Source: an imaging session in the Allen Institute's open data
# A motionless grating sets an idle visual cortex beating at 4 Hz

This mouse was supposed to watch a pattern of stripes and lick when it changed. For much of an hour it sat still and let the changes pass, and its primary visual cortex did something that nothing on the screen was doing. Thousands of neurons began to pulse together, nearly four times a second, in bouts of a second or two. The bouts filled half of the time that the mouse sat still before the stripes. They were rare when it sat just as still before a grey screen, and they receded for tens of seconds when a drop of water roused it.

During a bout the deepest neurons were strongly suppressed and the cortex's signal about the stripes fell by half. Even so, the population kept reporting which pattern was on the screen, and carried a faint negative of the one before.

## The circuit and the experiment

Primary visual cortex (V1) receives the eye's signals through the thalamus. They arrive mainly in layer 4 and spread up to layers 2 and 3 and down to layer 5. Cortex and thalamus also form a loop whose behaviour changes with arousal, so one image can meet very different circuits from one minute to the next.

The recording follows 3,931 cell bodies in one adult male mouse. They lie in eight planes, each 400 µm square, at nominal depths of 45 to 316 µm, and were imaged 9.5 times a second. Excitatory and inhibitory neurons both carry the fast calcium indicator jGCaMP8s, and cannot be told apart here. The indicator is tethered to ribosomes, which concentrates it in cell bodies. Activity is given in noise units, multiples of each cell's own frame-to-frame noise. Virtually no cell appeared in two planes, and the focus drifted by 1.5 µm at most.

The task is an early stage of change-detection training. A static grating stayed on the screen for a median of 8.6 seconds and was then replaced, without a gap, by one at right angles. This happened 361 times. Each orientation came in two versions, 180° apart, here called twins. Twins presumably differ only in where the light and dark bars fall. Five minutes of grey screen came before and after the task, and a repeated short film ended the session.

A lick within about 0.9 seconds of a change earned water. Free drops came with the first five changes and after every run of ten misses. The mouse earned water on only 32 of the other 329 changes, 20 of them in the first 11 minutes. It was also slow. Another 37 changes drew a lick that came too late but within two seconds, where stray licks would explain about six. The mouse moved the wheel for 13% of the hour. Below, "still" means at least ten seconds without wheel movement, licking or water.

## 1. The rhythm comes with a pattern and a still mouse

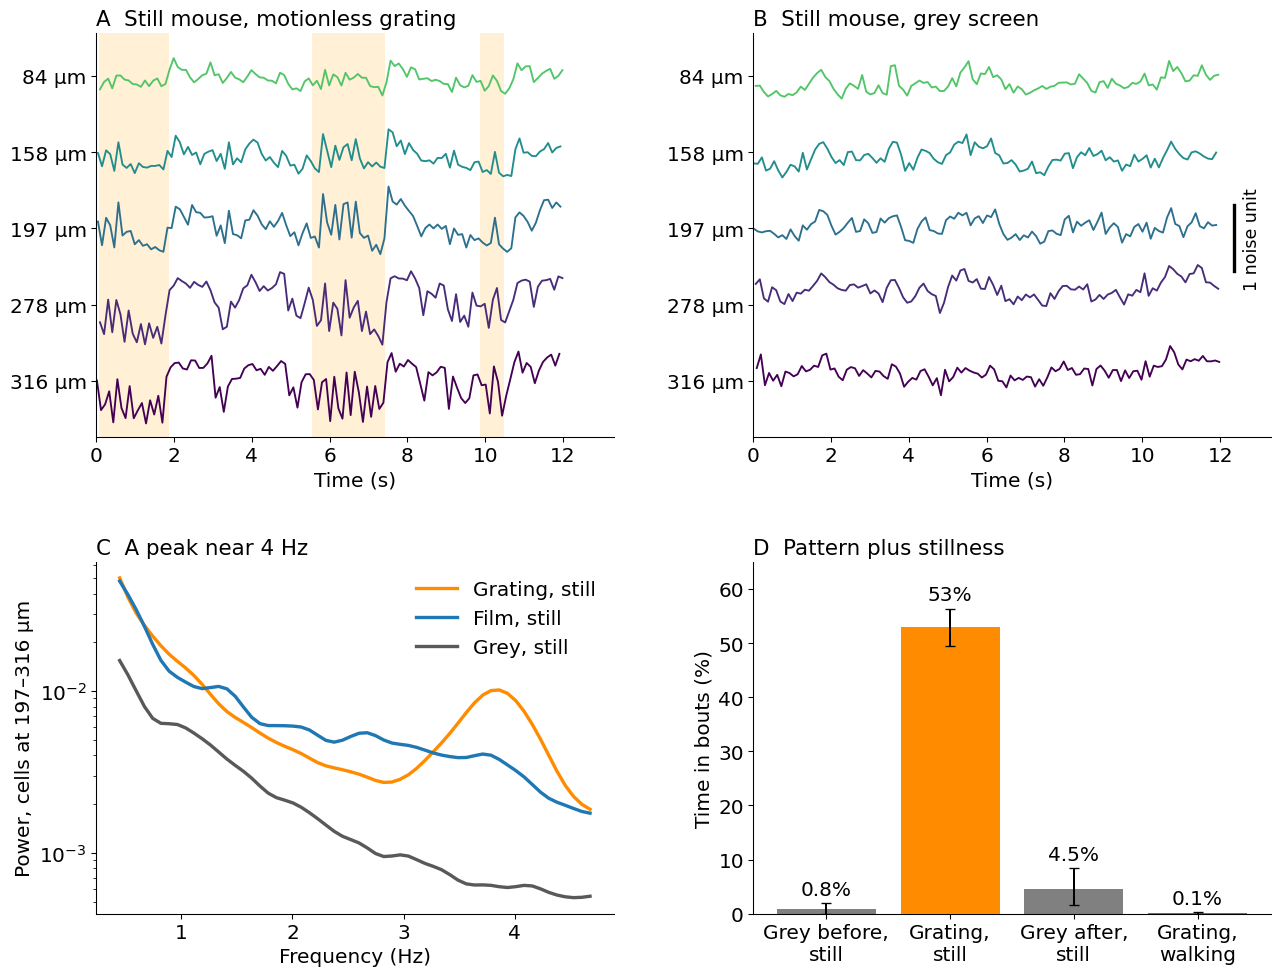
The traces above are averages of all cells at each depth, with bouts shaded. The task hour held 610 bouts. The median bout lasted 1.7 seconds, or six to seven beats, and the longest lasted 9.4 seconds. The median tempo was 3.85 Hz, and four bouts in five fell between about 3.4 and 4.2 Hz.

Bouts occupied 53% of still time in front of a grating. They occupied 0.8% of still time on grey before the task, 4.5% on grey after it, and 0.1% of the time spent walking in front of a grating. Power near 4 Hz was about 15 times higher with the grating than with grey. Growing fatigue does not explain this, since bouts took 49%, 57% and 52% of still time in the three thirds of the task. When the last grating gave way to grey, the mouse stayed motionless, yet bouts fell from 44% of the preceding minute to 10% of the next.

The kind of pattern mattered too. After ignored changes, one orientation sustained bouts 67% of the time and the other 53%. The film brought similar episodes for 36% of still time, so the state may not need a grating, but their beat was less regular and gave no clear 4 Hz peak.

Breathing or heartbeat could shake the tissue and mimic a rhythm, but shaking should not wait for a pattern, and it should brighten some cells while dimming others. Here 94% of cells followed the beat reliably, or about 60% once the glow of the surrounding tissue was fully subtracted, and almost all rose and fell together. The beat was nearly twice as large in cell bodies as in that tissue, and 30% larger in a selective cell when its preferred grating was showing. The planes were sampled at staggered moments, and their timing fits a true 4 Hz rhythm and not a faster one disguised by slow sampling.

Electrical recordings have described a similar 3–5 Hz oscillation in mouse V1, often compared with the human alpha rhythm. Visual stimuli can evoke it (Einstein and colleagues, 2017), and it has been tied to the loop with the thalamus (Nestvogel and McCormick, 2022), although not every study finds its source there. This is probably the same rhythm. Here it kept recurring long after any visual event, filling about 40% of still time even when the grating had stood unchanged for more than 12 seconds. A plausible guess is that steady visual drive pushes a poorly aroused loop into oscillation, and that neither the drive nor the low arousal usually suffices alone.

## 2. Each beat appears first in mid-column, and the deep cells lose the most

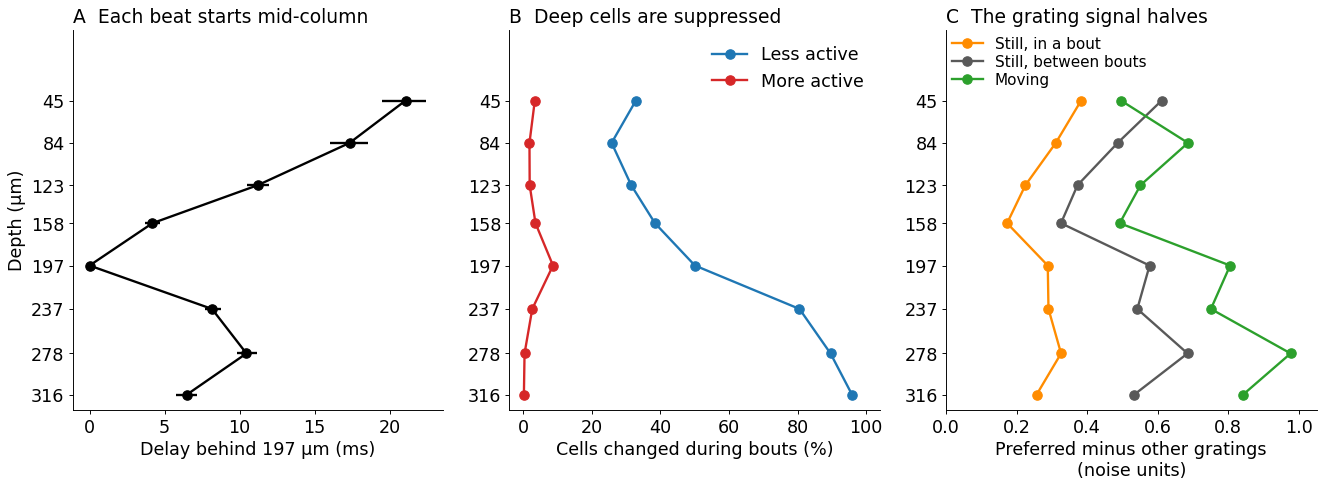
Cells at 197 µm led each cycle. Those above followed in order, 4 ms later at 158 µm, 11 ms at 123 µm, 17 ms at 84 µm and over 20 ms at 45 µm. The three deeper planes lagged by 6 to 10 ms. The cells at 197 µm were also the first to answer a change of grating. Each beat therefore seems to enter the column where vision enters it.

Despite their conspicuous peaks, bouts were periods of reduced activity. Compared with the gaps between bouts under the same grating, 32% of cells at 84–158 µm were reliably less active. The share rose to 50% at 197 µm, 81% at 237 µm, 90% at 278 µm and 96% at 316 µm. With the surrounding glow fully subtracted, it still rose from 17% to 74%. In the two deepest planes, mean activity fell from 0.38 to 0.02 noise units, below its level on a grey screen. Only 117 cells, 3% of the total, became more active, and 50 of these sat in the leading plane.

One plausible mechanism is a rhythmic volley from the thalamus, with a pause in drive or a wave of inhibition after each one. Cells receiving the volley directly would fire first and could even gain. Cells that normally fire steadily would lose most from the pauses. Cell bodies were small from 84 to 237 µm and about 40% larger in area at 316 µm, which suggests that the deepest planes pass from layer 4 into layer 5. The nominal depths are shallow for those layers, however, so the assignment is a guess. Differences in calcium handling between cell types could also contribute to delays this small.

## 3. Rousing the mouse stops the rhythm for tens of seconds, a new grating for about one

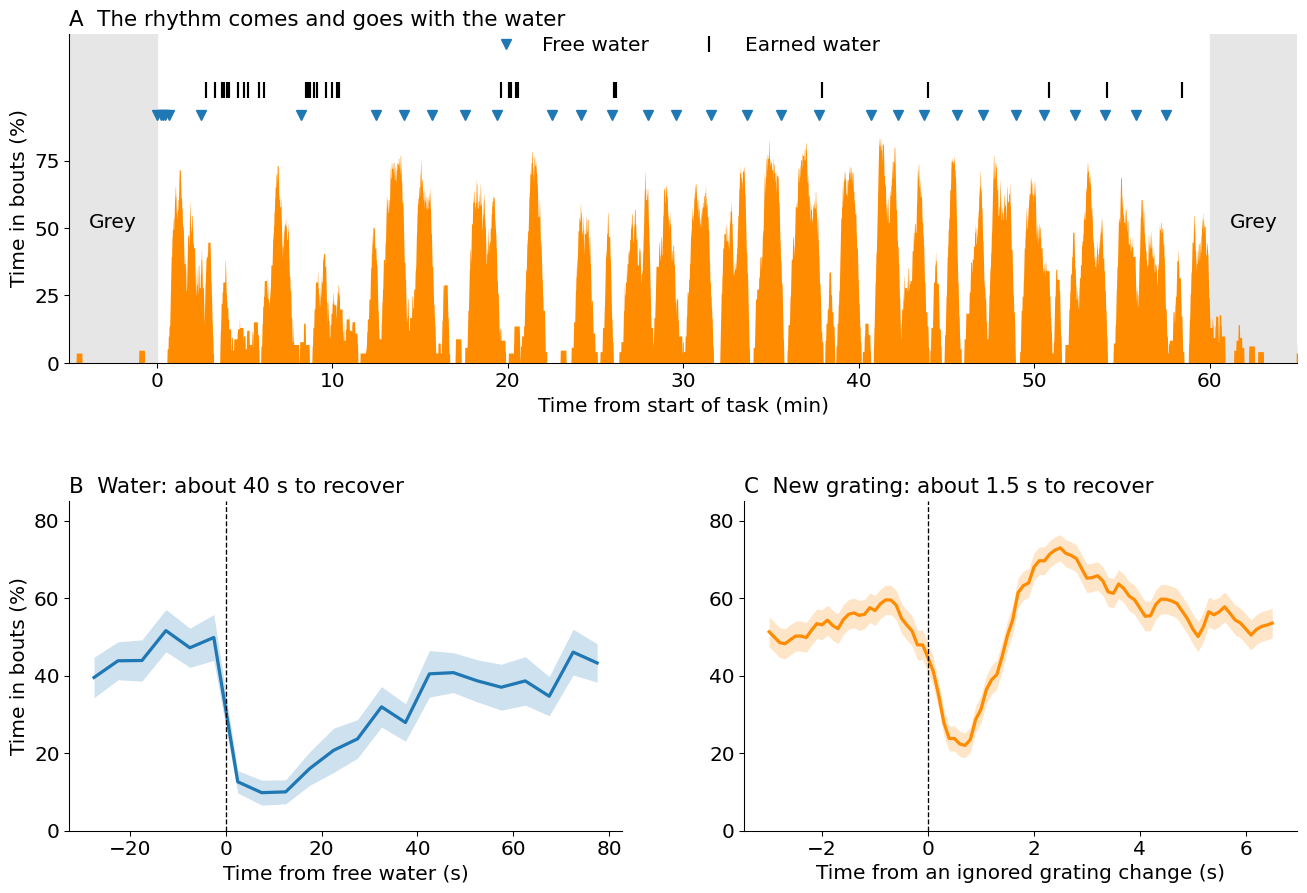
Because the mouse missed so often, free water arrived about every 110 seconds, and the state of the cortex cycled with it. Bouts filled 48% of the 20 seconds before a free drop and 12% of the period 2 to 20 seconds after. They declined after 23 of the 27 drops that followed a run of misses, and took about 40 seconds on average to regain most of their former share. After unrewarded changes with a similar starting level, bouts slipped only from 52% to 46%.

The lull mostly tracked the licking and fidgeting that the water set off. The same behaviour far from any water predicted a fall to 16%, close to the 12% observed. Bouts fell to 4% after the nine drops that brought the most wheel movement, but only to 21% after the nine that brought the least. Once the mouse had been still for ten seconds, they filled 46% of the time again, even within half a minute of a drop.

A change of grating had a much briefer effect. Across 162 changes that the still mouse ignored, the chance of being in a bout fell from 54% to 22% at 0.7 seconds. It was back by 1.6 seconds and overshot to 73% at 2.5 seconds. A new image first interrupted the rhythm and then promoted it.

Two time scales suggest two controls. A fresh surge of visual input may briefly push thalamus and cortex into steady firing. Arousal systems, such as those releasing acetylcholine and noradrenaline, could hold the loop in that mode for as long as the mouse is active and some seconds beyond. The dependence on state is stronger than in some earlier work: Einstein and colleagues found their oscillation about equally often at high and low arousal.

## 4. Cells hold a steady report of where the bars lie

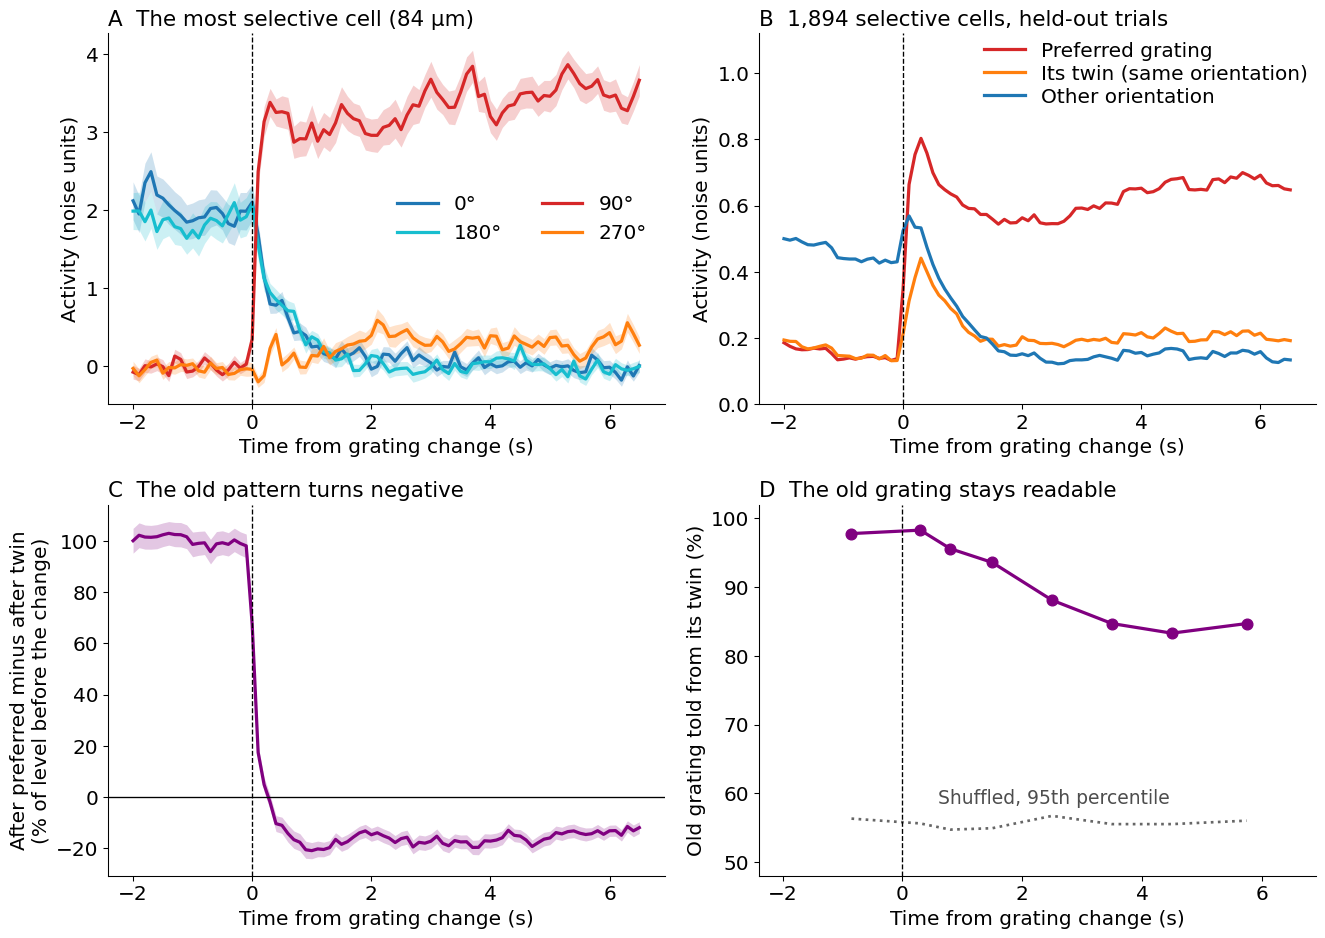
Average activity peaked 0.3 seconds after a change and was back at baseline by 1.3 seconds. That might suggest that V1 stops responding to an unchanging image, but individual cells did not stop (panels A and B). Between 3.5 and 6.5 seconds after the change, 76% of cells still distinguished among the four gratings, against none when the labels were shuffled. For the 41 gratings that lasted more than 15 seconds, the selective signal was as large at 12–15 seconds as at 4–7 seconds. Preferences were also stable across the hour, with a correlation of 0.91 between its first and last thirds.

Orientation alone was a poor description of these preferences. Among 1,894 clearly selective cells, measured on trials not used to choose them, the preferred grating produced 0.66 noise units of activity. Its twin produced 0.21 and the other orientation 0.15. To the typical cell, the same stripes in a different position were nearly as ineffective as stripes at right angles. The raised starting level of the blue curves arises because the preferred grating often came just before.

Many cells took part, but few did most of the work. The most selective tenth carried 70% of the variance that distinguished the gratings. On a typical single change only 3.5% of cells jumped by more than two noise units, against 0.8% in an equal interval without a change.

This is the behaviour expected of simple cells, whose receptive fields have separate regions for light and dark. A bar resting on the right region can keep driving such a cell. Small eye movements may help to refresh that drive, but they were not measured.

## 5. Bouts halve the visual signal without erasing it

The selective signal, a cell's activity for its preferred grating minus its activity for the others, averaged 0.53 noise units between bouts and 0.27 within them. It was lower within bouts in virtually every test presentation that contained both states. The ratio was the same when the glow of the surrounding tissue was fully subtracted. While the mouse moved, the signal rose to 0.75, so it spanned almost a threefold range under the same images.

Upper cells lost about 40% of their selective signal even though their mean activity changed modestly (panel C of the depth figure). The message thus weakens throughout the column, as would be expected if the cells' shared input were being chopped into pulses.

The cost depends on how many cells are consulted. From a single tenth-of-a-second snapshot, 100 random cells identified the grating 80% of the time between bouts and 61% within them, where chance is 25%. The whole population scored 99.7% and 98.9%.

During movement 100 cells did better still, at 85%, yet the whole population scored only 95.6%. Nearly all of its errors came from three presentations in which a grating was taken for its twin. Occasional shifts of gaze could explain this, since they would move the bars across receptive fields while leaving their orientation intact.

## 6. The previous grating leaves a negative image

Each grating could follow either twin of the other orientation, so identical images were seen with two different pasts. In 1,063 cells that clearly preferred one twin, the preference reversed about 0.3 seconds after that grating disappeared (panel C of the last figure). From then on, these cells were less active if they had just seen their preferred twin than if they had seen the other.

From 1 to 6.5 seconds the reversed signal held at 16% of the original size. It had the reversed sign on 80% of 178 test changes, and in long presentations about half of it remained at 9–12 seconds. At 5–6.5 seconds into a new grating, the population still revealed which twin had come before on 85% of trials, where chance is 50% (panel D).

Longer exposure left a stronger trace: 12% after gratings that had lasted under 8 seconds and 23% after those lasting over 12. The trace was also about half as large in the still mouse as in the active one, but the effect of exposure remained after allowing for time spent in bouts.

Lingering calcium cannot be the cause, because it would preserve the old preference. The reversal was also present in the uncorrected fluorescence. The probable cause is local adaptation: parts of the pathway that have faced a bright or a dark bar for seconds respond differently to whatever comes next. Other work shows that position-specific adaptation in mouse V1 can be inherited from the thalamus (Dhruv and Carandini, 2014), although fatigue of the cortical cells themselves would also fit. Whether the mouse saw an afterimage is unknown.

## 7. The cortex registered the changes that the mouse missed

It is tempting to blame the misses on the rhythm. The mouse caught 3 of 116 changes that arrived during a bout and 29 of 213 that did not. But both bouts and misses followed the animal's engagement. It caught 30 of 130 changes when it had licked in the previous 20 seconds, well above the roughly 4% expected from stray licks, and only 2 of 199 otherwise. Within those engaged periods, the rhythm just before a change did not reliably separate hits from misses, though only 16 such changes arrived during a bout.

A bout did not block the new image. With the average grating-specific onset response set to 1, changes missed by the still mouse evoked about 0.8 during a bout and 0.94 between bouts. This loss, 10–20% and near the limit of detection, agrees in direction with the reduced responsiveness reported by Einstein and colleagues. It may be small because a whole new grating is strong enough to break the bout. Broader state also mattered. The response was 0.89 on misses by the still mouse, 1.08 on misses when it had recently been active, and 1.22 on hits. The last two were not reliably different, though 32 hits make a weak test and a quarter of those misses were late licks.

Half a second to a second after a change that the still mouse ignored, the population identified the new grating in 97% of snapshots. The information needed for the task was present in V1. The failure probably lay in motivation, or in the still weak and slow link between seeing a change and licking.

## What this session leaves open

These results come from one patch of cortex in one mouse on one day. The thalamus was not recorded, and pupil size was not available, so the thalamic origin of the beat and the role of arousal remain inferences. Familiar stimuli are known to promote 4–8 Hz oscillations in V1 (Kissinger and colleagues, 2018), and one session cannot say whether earlier training prepared this rhythm. Bouts were already common in the first few minutes of the task.

What the session does show is that poor performance early in training can coincide with a distinct cortical state. For a third of this hour, V1 was pulsing at 4 Hz with its deep cells suppressed and its visual signal halved, while still holding an accurate account of the screen.

